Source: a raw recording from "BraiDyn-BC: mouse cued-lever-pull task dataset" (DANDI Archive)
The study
An open collection linking wide-field cortical calcium imaging to behaviour while 25 mice learned, over 15 sessions, to pull a lever for water. Water-restricted, head-fixed mice must pull with the right forelimb within 1 s of a tone and hold.

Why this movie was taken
It is one excerpt of many, from training day 9 of an awake female VGluT1-Cre::Ai162 mouse, not chosen for its content. GCaMP6s in excitatory neurons reports population calcium, not single cells, through the intact skull. Left panel: blue-excited fluorescence, fixed contrast. Right panel: blue minus violet dF/F, reducing blood-flow signals (some remain on vessels), against each pixel's 25th percentile in the clip; black -4.8%, white +24.4%. Olfactory bulbs at top, visual cortex at bottom, left hemisphere on the left. The clip runs 0-59.4 s, 199 frames of about 0.3 s, each averaging 9 raw frames, so faster events are blurred. Tone 3.9 s (successful pull), water 4.3 s. Pulls start at 4.1, 9.1, 14.0, 17.9, 19.5, 23.1, 27.1, 31.3, 35.4, 40.0, 44.9, 49.9 and 55.5 s; licking is recorded around each. No scale.

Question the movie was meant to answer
How, where and when does activity across dorsal cortex change, if at all, around the tone, water, pulls, licks and body movement?

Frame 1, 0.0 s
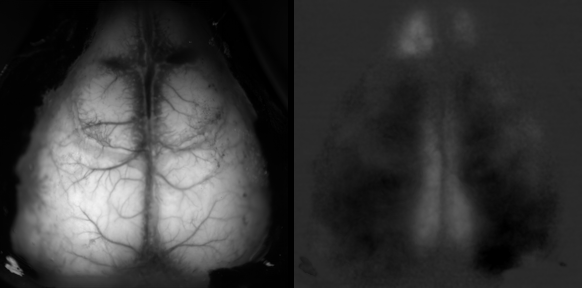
The excitatory neurons of the mouse's dorsal cortex carry GCaMP6s, which brightens when spiking and synaptic input let calcium in. Seen through intact skull, each spot pools many cell bodies, dendrites and axons, and the sensor's slow decay stretches brief bursts over a second or so. Motor areas lie anteriorly, somatosensory areas laterally, visual areas posteriorly, and retrosplenial cortex along the posterior midline, with the olfactory bulbs in front. From other work, left motor and forelimb somatosensory cortex help control the right forelimb, while licking and body movement often recruit both hemispheres widely. The experiment asks how these areas respond around tone, pull, water and licking in a partly trained animal.

Now, about 4 s before the tone, the cortex is quiet but not uniform. Retrosplenial cortex is modestly active on both sides, as paired bands that widen posteriorly, while much of motor, parietal and lateral visual cortex lies below its own clip baseline. This probably reflects an internally driven, still state, though one frame cannot show that, and residual blood signal from the midline sinus could contribute. The bulbs are also raised, the left more than the right, perhaps from sniffing or odour input.

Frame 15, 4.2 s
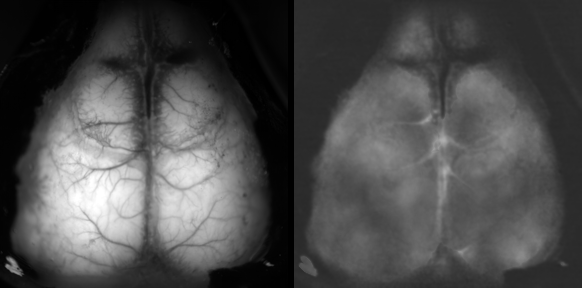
Around the tone and pull, excitatory populations across both hemispheres become active together, replacing a run of regional, mostly paired events in a nearly motionless mouse. The retrosplenial bands faded within 0.6 s. At 1.2 s anterolateral frontal cortex on both sides (about 13% dF/F) and visual cortex, mainly right (15% against 5%), flared together. At 2.7 s both visual cortices flared (16-18%) with little frontal activity, and by 3.6 s only the right remained. No cue, pull or lick is recorded then, and the load sensor reads only 0.1-0.3 of the session average, so large body movement is an unlikely driver. These events were probably internally generated, though gaze, whisking or visual input could contribute.

At 4.2 s, central somatosensory cortex, which had stayed low, joins frontal and lateral areas about equally on both sides (near 10%), so control of the right forelimb alone does not explain it. Sound, licking from 4.0 s, the pull from 4.1 s and arousal are probably mixed here; reward is unlikely to have started it, since a weak rise is already present at 3.9 s and water arrives at 4.3 s. The sharp rise along the midline sinus and its veins is probably residual blood signal, because the cortex barely shifts sideways, and some of the diffuse brightening may share it.

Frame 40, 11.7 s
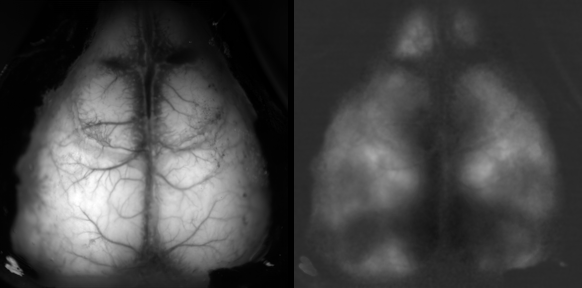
Sensorimotor populations in both hemispheres are recruited twice, and each time activity lasts about as long as the lever is held. After water, by 5.4 s, activity concentrates in a frontal-to-limb somatosensory band, stronger on the right (21% against 13%), so it is not simply drive to the right forelimb; licking, posture and arousal probably contribute. The sides are equal by 6.3 s. The band is halved by 7.8 s and nearly gone by 8.4 s, after licking and the pull end at 6.7-6.8 s, as retrosplenial cortex falls dark.

Licking resumes at 8.8 s, and at 9.3 s the left side leads (18% against 12%), brightest near the presumed forelimb area, fitting contralateral control and touch feedback. By 10.5 s the right has caught up, most strongly in a more medial patch, perhaps hindlimb or trunk cortex. With no listed tone or water here, neither is needed for this pattern. The sinus brightens again within about 0.3 s of the pull, probably too fast for neurally driven blood flow, and the cortex hardly moves sideways, favouring venous pressure, vessel constriction or movement toward the lens.

By 11.7 s sensorimotor activity persists while retrosplenial cortex is low. Licking stopped at 10.1 s but the lever was held to 11.6 s, so recorded licking alone does not sustain it. Visual cortex acts separately, with a right patch at 7.8 s and a left one now.

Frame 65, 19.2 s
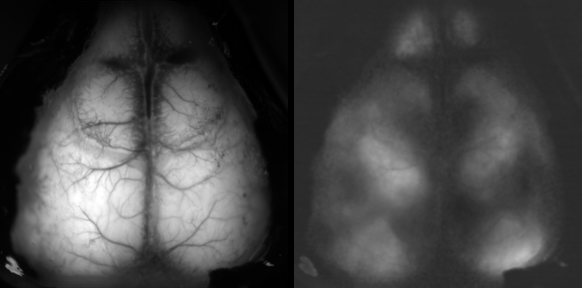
Excitatory populations pass from sensorimotor to visual and back to sensorimotor recruitment, and two successive pulls meet very different cortical states. Sensorimotor activity wanes by 12.9 s, then frontal and lateral sensorimotor cortex are broadly active on both sides at 14.1 s, just after the 14.0 s pull. Only about 1% of rise is visible in the preceding 0.3 s, so clear preparation is not seen, though slow GCaMP6s and frame averaging could hide it. By 15.6 s activity is strongest in paired medial, perhaps hindlimb or trunk, patches, with lateral and visual cortex still raised. Both bulbs peak, left above right, perhaps through sniffing.

At 16.8 s both visual cortices flare (16-17%) while central somatosensory cortex is low and body movement is only 0.2 of average. The flare is gone by 17.4 s, leaving weak retrosplenial bands. A visual flare also came before the first pull, but at 12.9 s visual cortex was low, so it is not a consistent prelude; arousal, eye movement or stray light could drive it better than large body movement.

The 17.9 s pull thus starts with sensorimotor cortex nearly quiet. Limb bands appear on both sides by 18.3 s, and by 19.2 s they are left-stronger, mainly in the medial patch (12% against 6%), fitting right-body feedback or preparation for the 19.5 s pull. Visual cortex and the bulbs are active with them. The sinus signal returns at both pulls, weakly at the second.

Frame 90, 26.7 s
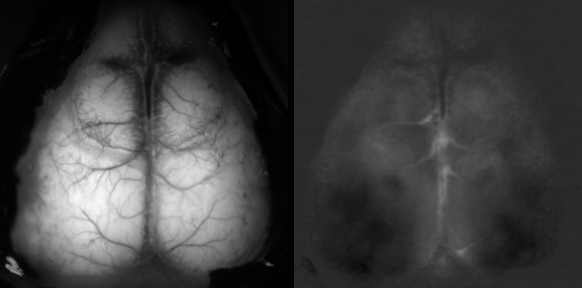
Excitatory populations repeat a post-pull sequence, with limb somatosensory cortex active first and visual cortex dominating later. By 20.1 s the right forelimb area has overtaken the left (16% against 12%). This sensorimotor activity collapses by 21.6 s, when a left visual patch stands out; the right joins by 21.9 s (6-7% each), and at 22.8 s most cortex and both bulbs are low.

After the 23.1 s pull, limb bands, visual cortex, mainly left, and bulbs are active together at 24.3 s, resembling 19.2 s. Since no pull follows soon, preparation is less needed to explain the pattern; touch feedback, licking or sniffing probably contribute.

By 25.5 s both visual cortices flare (13-14%) while frontal cortex is dark, and retrosplenial bands follow at 25.8-26.1 s. Body movement is low, so a change in arousal or gaze is likelier than a bodily cause. By 26.7 s visual cortex is below baseline. The sinus and its veins now brighten about 0.4 s before the 27.1 s pull, so the pull itself cannot be the trigger. Lick contacts begin at 26.6 s, so licking, or jaw and body movement with it, probably is.

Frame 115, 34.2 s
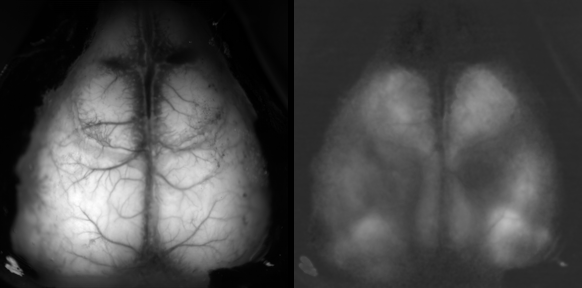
Excitatory populations repeat the limb-first, visual-later order after two more pulls, but with different strength and timing. By 27.0 s the left forelimb area is more than twice as active as the right (18% against 8%), and it reaches 23% against 13% by 27.6 s, the strongest left bias so far, fitting right-forelimb control and touch feedback. By 29.1 s activity has shrunk to medial, perhaps hindlimb or trunk, patches as visual cortex rises and frontal cortex falls. At 30.0 s both visual cortices flare strongly (17-19%), and nearly all cortex is low by 30.6 s.

The 31.3 s pull meets this quiet state, and by 31.8 s limb cortex responds more weakly and evenly (12-13%). Similar pulls therefore do not fix response size; effort, licking or arousal may set it. The bulbs peak about 1.5 s after both pulls (28.6 and 32.7 s), but only half as strongly the second time, perhaps through sniffing.

At 33.9 s frontal cortex becomes active on both sides while visual cortex is still below baseline. By 34.2 s limb cortex is low while frontal, retrosplenial and visual areas, especially right visual, are active together. No lick or pull is recorded then, so this is probably an internally driven shift, but unlisted face movement or visual input could also explain it. Unlike at 25.5 s, frontal cortex leads the visual rise.

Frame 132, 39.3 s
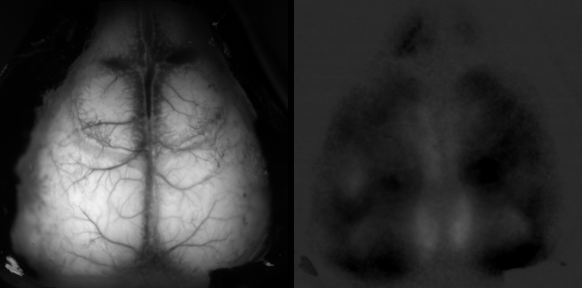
Excitatory populations run through the limb-first, visual-later sequence again, starting from a broad lull. Both visual cortices peak at 34.5 s (14-16%) as frontal activity fades, and both have mostly subsided by 35.1 s, just before the 35.4 s pull. By 36.0 s frontal-lateral and limb somatosensory cortex are active on both sides while medial frontal cortex stays lower, fitting combined limb, mouth and posture signals. The sinus brightens too, then fades by 36.6 s while sensorimotor activity persists, so vessel signal alone cannot explain that activity.

Sensorimotor cortex collapses by 37.5 s, about 1 s after licking and the pull end, while the bulbs stay bright, suggesting separate drive, probably sniffing. At 38.4 s both visual cortices flare with retrosplenial and right-stronger medial frontal bands, although the body is nearly still (0.1 of average); by 39.3 s only weak retrosplenial activity stands out.

Strong paired visual flares have now followed pulls by about 2.4-3.2 s five times, weakening a purely random origin. They also precede the next pull by 0.9-1.6 s, so a post-movement change in arousal or gaze cannot be separated from a pre-pull state, but large body movement is not needed.

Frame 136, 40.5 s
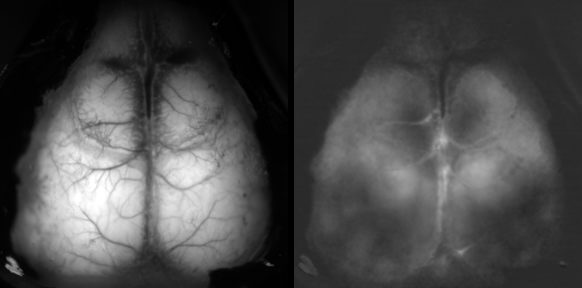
Excitatory populations switch from a weak retrosplenial state to broad sensorimotor activity around the 40.0 s pull, and the areas rise together. Up to 39.9 s, frontal, limb and posterior visual cortex and the bulbs are low, the body is nearly still, and the retrosplenial bands strengthen slightly. No sensorimotor build-up is visible, though slow GCaMP6s and frame averaging could hide brief preparation.

By 40.2 s frontal-lateral, forelimb and medial, perhaps hindlimb or trunk, areas have each risen by about 5-7% dF/F on both sides; the medial patches look late only because they started lowest. By 40.5 s they have climbed fastest and are the most active cortex in both hemispheres (12-14%, against 6-8% frontally). This fits a shared movement, mouth or arousal drive reaching many areas at once, with added feedback from bracing or whole-body movement in the medial patches. The near symmetry argues against right-forelimb drive alone.

The sinus and its veins brighten sharply in the same 0.3 s, so timing cannot separate vessel from cortical signal here. The retrosplenial signal beside the sinus also steps up, to about 7%, and may partly share that vessel component. The bulbs recover only weakly.

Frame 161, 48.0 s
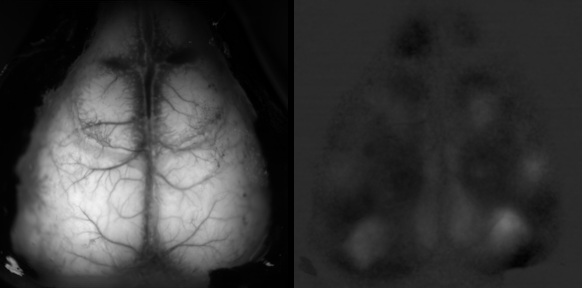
Excitatory populations complete two more post-pull sequences, in which visual recruitment overlaps limb activity instead of strictly following it. From 41.4 to 42.6 s the medial, perhaps hindlimb or trunk, patches are at their peak, especially on the right (22-23% against 15-17%), with both bulbs active and both visual cortices reaching 16-17% by 42.0 s. The sinus signal has largely gone, so it cannot explain this peak. The right bias points to left-body feedback or posture, not simply right-forelimb drive. Frontal-lateral activity is gone by 42.6 s while limb and visual activity persist. Both have mostly faded by 43.8 s, and at 44.4 s visual cortex flares again (15-17%), now almost alone and with the bulbs low.

The 44.9 s pull thus follows a strong visual state. At 45.6 s frontal-lateral and limb cortex are active again while visual cortex remains raised, so the two can coexist. Limb bands outlast frontal activity at 46.8 s. The bulbs peak late, at 46.5 s, perhaps with sniffing.

By 48.0 s only weak retrosplenial bands and small patches, mainly right visual, remain. The visual activity after this pull never reaches the 44.4 s flare, so similar pulls need not produce equal flares; arousal or gaze may set their size.

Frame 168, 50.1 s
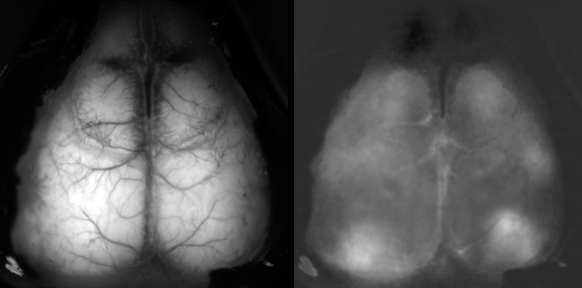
Excitatory populations change in stages before the 49.9 s pull, unlike before the 40.0 s pull. At 48.3-48.6 s right visual cortex falls dark while a left visual patch persists, and at 48.6 s anterolateral frontal cortex shows a small, wavering rise on both sides (2-3%), 1.3 s ahead of the pull. Retrosplenial, medial frontal and both visual cortices join by 49.2 s and strengthen at 49.5 s (retrosplenial 7-8%, visual 9-13%), while the limb somatosensory areas stay low. The body is nearly still (0.1 of average for 48-50 s) and licking starts only at 49.8 s, so recorded licking or large movement does not explain this; preparation, arousal or gaze could.

Frontal and lateral cortex then rise broadly at 49.8 s, in a frame that may include the pull, and limb cortex fills in by 50.1 s, more on the left, fitting right-forelimb feedback. Visual cortex stays strongly active, whereas retrosplenial bands no longer stand out. The sinus sharpens last, so it cannot explain the earlier changes; the bulbs stay low.

This visual rise starts about 4 s after the previous pull, which weakens the fixed 2.4-3.2 s post-pull lag suggested earlier.

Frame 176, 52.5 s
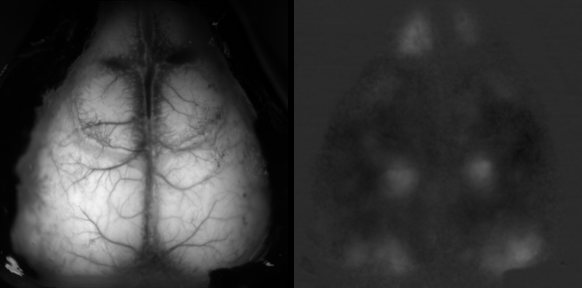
After the 49.9 s pull, excitatory populations show visual activity first, with limb somatosensory cortex joining it. At 50.4 s the right visual peak weakens while the left persists and limb activity spreads. By 51.0 s strong limb bands cover both hemispheres, extending to medial, perhaps hindlimb or trunk, patches that are slightly brighter on the right through 51.6 s. As after the 40.0 s pull, this suggests bracing or whole-body feedback beyond the right forelimb. The sinus signal is largely gone by 51.6 s while the patches remain strong, so it cannot explain them.

The lever is released and licking stops at 51.0-51.1 s. Between 51.6 and 52.2 s frontal and lateral sensorimotor activity then collapses to baseline or below, leaving the medial patches and posterior visual cortex, both fading by 52.5 s. Forelimb cortex drops from about 15% to 2% in 0.9 s, as expected if movement and its feedback end together; loss of a shared movement or blood component may add to falling neural activity. The bulbs recover by 51.0 s and outlast the collapse, more strongly on the left, again suggesting separate drive, perhaps sniffing.

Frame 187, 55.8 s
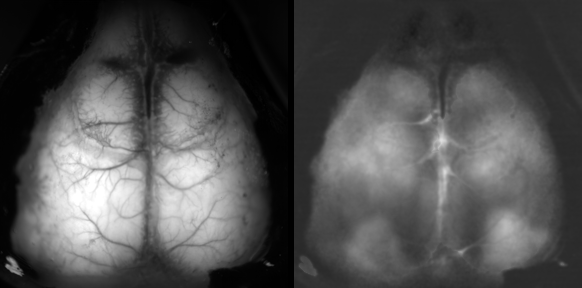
Excitatory populations pass from limb to visual recruitment, through a broad lull, and back to sensorimotor activity at the next pull. By 53.1 s both visual cortices flare, the right more strongly (19% against 11%), with weaker frontal and retrosplenial bands, while limb cortex is low; frontal cortex peaks just after, at 53.4 s. This flare comes about 3.2 s after the 49.9 s pull, so visual activity both preceded and followed the limb phase. Body movement averages only 0.1 of normal, so arousal or gaze remains a likelier drive than large movement.

The flare has largely gone by 53.7 s, and most cortex is low at 54.0 s. A left visual patch, more medial than the earlier flare, appears by 54.6 s while right sensorimotor cortex is darkest, so the hemispheres can differ.

At 55.2 s limb cortex is still low, with no frontal and retrosplenial build-up like that before 49.9 s. At 55.5 s, as the brief pull starts, both visual cortices jump (right 14%, left 9%) while limb cortex has barely risen. By 55.8 s sensorimotor and both visual areas are active, fitting movement, touch and arousal. The sinus and its veins brighten too, so a shared movement or blood component may contribute. The bulbs stay low.

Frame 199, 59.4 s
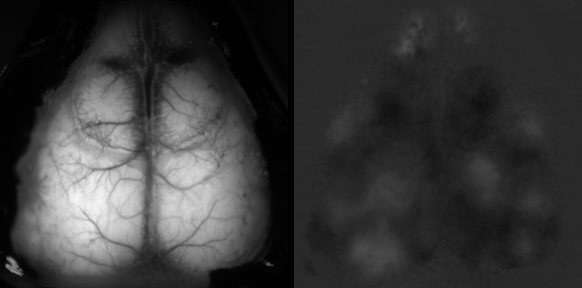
Excitatory populations run through one more limb-cortex response and then settle into a broad lull, this time without a dominant visual flare before the clip ends. By 56.4 s, 0.9 s after the pull, the left presumed forelimb area is the most active cortex (about 24% against 17% on the right), fitting right-forelimb touch and movement feedback. The pull lasted only 0.2 s yet gives one of the strongest limb responses, so pull length does not set its size. The medial, perhaps hindlimb or trunk, patches rose along with the forelimb areas but peak later: by 57.0 s they are strong on both sides, and by 57.6 s the compact right one is brightest. This again suggests bracing or whole-body feedback outlasting the forelimb phase. The sinus signal has more than halved by 57.0 s, so it cannot explain the patches.

Frontal activity collapses by 57.6 s, while limb cortex fades gradually to 59.4 s, probably through waning input plus slow GCaMP6s decay. The bulbs rise late and outlast frontal cortex, left more than right, perhaps with sniffing.

Visual cortex stays only moderately active (10-12% at most) and has mostly faded by 59.4 s, 3.9 s after the pull. A strong flare in the 2.4-3.2 s window is therefore not obligatory, though one as late as that at 44.4 s would fall outside the clip; arousal or gaze may decide whether it occurs.

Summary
Excitatory neurons across dorsal cortex work as shifting, mostly paired regional networks, and GCaMP6s reports their pooled calcium as slow waves of recruitment. The cortex began with modest retrosplenial activity (0.0 s); frontal and visual cortex flared together at 1.2 s and both visual cortices at 2.7 s, before any listed event and with the body nearly still. Around the tone and first pull (4.2 s), frontal, lateral and central somatosensory cortex became active together.

Later pulls often brought a similar sequence. Frontal-lateral, forelimb and medial, perhaps hindlimb or trunk, areas usually rose within about 0.1 s of each other, sometimes left-led (9.3, 27.0, 56.4 s). Frontal activity fell first and the medial patches peaked later and lasted longer (29.1, 42.0, 57.0 s). The bulbs peaked about 1.4-2 s after most pulls. Visual cortex often flared later (16.8, 25.5, 30.0, 38.4, 53.1 s), followed by a lull or weak retrosplenial activity (30.6, 39.3 s).

The sequence was not fixed. Visual cortex was active beside limb cortex at 19.2 and 42.0 s, rose before the 44.9 and 49.9 s pulls, and did not dominate in the 3.9 s after the last. Starting state, effort, licking, posture and arousal probably shaped each response.

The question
The movie answers partly. Activity changes around pulls are clear and widespread: sensorimotor cortex in both hemispheres rises within about a second (4.2, 9.3, 27.9, 36.0, 40.5, 55.8 s), stays up while the lever is held (4.1-6.8, 9.1-11.6 s), then declines. Body movement, recorded only as 2 s averages, tracks limb cortex closely (r 0.7-0.8) but not visual cortex (r 0.1). Such widespread movement-related activity is known from other tasks (PMC8324299). Left-stronger forelimb activity at 27.0 and 56.4 s fits right-forelimb control and feedback, but right-biased phases show that other drives matter. Frontal, retrosplenial and visual changes preceded the 49.9 s pull (48.6-49.8 s), but no sensorimotor build-up was visible before 40.0 s.

Tone and water effects cannot be isolated here, because each occurred once, within 0.4 s of a pull. In this mouse on day 13, a tone without a pull changed limb cortex by only about 5%. Licking accompanied every pull, so the two cannot be separated; near 26.7 s licking, vessel signal and early limb activity preceded the pull. Vessel signal contaminates pull frames such as 50.1 s, although the cortex hardly shifted sideways.

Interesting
1. Visual cortex flared on both sides without a listed visual stimulus, before the first pull and about 3 s after many pulls, often while body movement was low. This could reflect arousal, gaze shifts or stray light. Abnormal synchronous events, reported in some GCaMP6 mouse lines (PMC5604087), are another possibility. I am confident of the flares, less of the cause. Pupil and eye tracking, local field potentials, and recordings in full darkness would help separate these.

2. The medial somatosensory patches usually started with frontal and forelimb cortex but outlasted them, often more strongly on the right (5.1, 42.0, 57.6 s), though the right forelimb pulls. They could report left-sided bracing or trunk posture. I am fairly sure of the longer duration, less of the body part. Hindlimb and trunk touch mapping, with paw-force or muscle recordings, would test this.

3. The olfactory bulbs often rose late and outlasted frontal cortex (37.5, 52.2, 57.6 s), yet were low at 50.1 s. Sniffing after the pull or during licking could drive mitral and tufted cells; residual movement or blood signal is an alternative. I am moderately sure they are separate from frontal cortex. Respiration recording with nostril block, plus non-calcium-dependent fluorescence controls, would test it.

